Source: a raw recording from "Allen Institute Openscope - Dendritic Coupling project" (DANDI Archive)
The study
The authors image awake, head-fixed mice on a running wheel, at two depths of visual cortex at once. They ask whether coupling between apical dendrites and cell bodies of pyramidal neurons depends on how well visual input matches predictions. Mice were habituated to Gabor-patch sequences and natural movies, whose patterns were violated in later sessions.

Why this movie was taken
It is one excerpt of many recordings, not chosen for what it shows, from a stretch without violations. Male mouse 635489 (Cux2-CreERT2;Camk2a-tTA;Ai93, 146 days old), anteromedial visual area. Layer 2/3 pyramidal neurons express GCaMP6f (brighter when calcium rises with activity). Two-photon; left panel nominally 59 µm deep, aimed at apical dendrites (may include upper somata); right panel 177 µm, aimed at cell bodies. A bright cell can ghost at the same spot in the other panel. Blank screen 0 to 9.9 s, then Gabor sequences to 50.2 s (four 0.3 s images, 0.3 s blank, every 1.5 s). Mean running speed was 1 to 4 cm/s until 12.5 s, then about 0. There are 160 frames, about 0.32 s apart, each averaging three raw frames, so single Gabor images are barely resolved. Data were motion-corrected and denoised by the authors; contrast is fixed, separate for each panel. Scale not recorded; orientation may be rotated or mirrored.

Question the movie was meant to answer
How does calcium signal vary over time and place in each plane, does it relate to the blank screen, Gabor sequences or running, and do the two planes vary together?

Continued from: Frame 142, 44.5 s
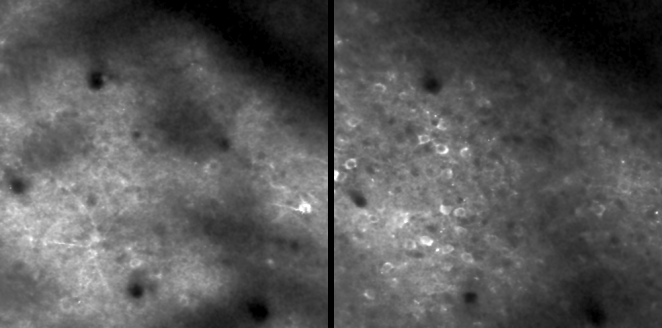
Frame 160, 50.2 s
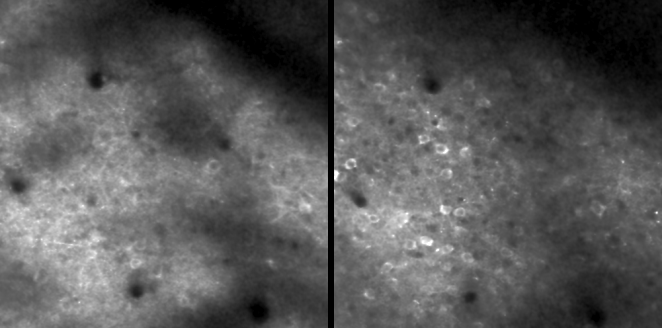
The formerly bright shallow cell fires repeatedly before its calcium has cleared. After the 44.5 s burst its soma never returns to baseline: it rises again at 46.1 s, stays elevated through 47.3 s, is saturated and filled at 47.6 to 48.0 s with several converging processes brighter too, and is close to the mesh by 50.2 s. Soma and adjoining process changing together again suggests spikes invading the arbor, followed by extrusion. The oblique dendrite beneath joins the last burst, though it has also lit alone. The thick outlying process and a short one near the vessel shadow light at 46.4 s and fade by 47.3 s, out of step with the last burst, so they probably belong to other cells.

In the deep plane, a profile beside a vessel flares at 46.1 to 46.4 s and has mostly faded by 47.3 s, other small profiles flare near 47.0 s, and the ring-shaped soma that burst at 4.4 and 31.2 s rises at 48.0 s, without a shallow copy. The shallow soma's three peaks fall 0.1 to 0.6 s into consecutive-but-irregular Gabor cycles; the first began before its sequence and earlier cycles lacked such peaks, so visual timing stays unproven. Across the recording, activity is sparse and continues through blank screen, Gabors, walking and rest. Coincidences between planes do not establish dendrite–soma coupling, since ghosts are possible and partner cells were not traced.

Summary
Layer 2/3 pyramidal neurons integrate inputs on apical dendrites and cell bodies. Spikes and dendritic events admit calcium, which pumps then clear while GCaMP6f reports the balance. Activity here was sparse and mostly brief: individual deep somata flared and faded over about a second or more (near 0.9, 4.4, 31.2 and 37.2 s, with one soma bursting at 4.4, 31.2 and 48.0 s) while most rings held baseline.

One shallow cell was different. Its soma was intensely bright at 0.0 s, nearly lost saturation at 3.2 s, refilled, dipped at 10.7 s, refilled again by 11.7 s, and had mostly cleared by 16.7 s. The same soma fired weakly at 24.0 and 36.0 s, showed a partly dark centre, and fired more strongly at 39.4, 44.5 and 48.0 s. A second shallow neuron lit its soma and radiating dendrites at 41.7 s. Other shallow clusters flared independently, some more than once (7.6 and 11.4 s; 18.0 and 27.8 s).

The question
Partly answered. Signal varies mainly by cell and process. Flares were spread across the Gabor cycle, with no population response locked to sequence onset; weak or selective responses could be missed because single images are barely resolved. Both planes had most flares in the first 5 s (blank, walking) and at 35 to 40 s (Gabors, rest), so neither screen nor running explains them simply. Deep cells fell silent from about 7.5 to 10 s while the mouse still walked. In published recordings, running preferences of single neurons in visual areas including this one are mixed (PMC8967903). The bright cell's decline coincides with stopping, but it happened once, and the cell later fired at rest.

Between planes, individual flares mostly differ, but groups of cells rose together near 35.0 and 37.2 to 37.9 s. The diffuse signal also wavers by about 1% in step in both planes, even in dim tissue, as in other animals' recordings, so shared light or motion may contribute. Shallow marks exactly over deep flares averaged about 15% of the deep rise here, similar in other recordings, as ghosts would be. Their size varies greatly, and partners were not traced, so dendrite–soma coupling is unresolved.

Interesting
1. The bright shallow cell held high, fluctuating calcium for 12 s, then recovered. Prolonged firing, store release or transient overload could explain it. Its later dark-centred bursts, and its unremarkable look in the same mouse's recording a day later, argue against permanent damage. Targeted electrical recording with imaging, plus post hoc identification, would separate these and exclude glia.

2. Processes around that soma lit at different times (1.9, 7.6 and 40.1 s). After 18 s its adjoining process followed the soma closely (correlation 0.94), but the oblique dendrite (0.50) and thick outlying process (0.37) did not, so crossing dendrites of other cells are the likelier reading. In deep layer 5 neurons of primary visual cortex, only about 3% of tuft transients were confined to one branch (PMC6974354). Sparse labelling and volumetric imaging would decide.

3. The radiating neuron's straight dendrite showed one bright spot at 27.8 s without its soma, then filled with the whole arbor at 41.7 s. This may be a local event in a dendrite that spikes can also invade. A neighbouring stretch that lit at 29.3 s did not join at 41.7 s, so it is probably another fibre. A glutamate sensor on a reconstructed dendrite would show whether synaptic input precedes the spot.

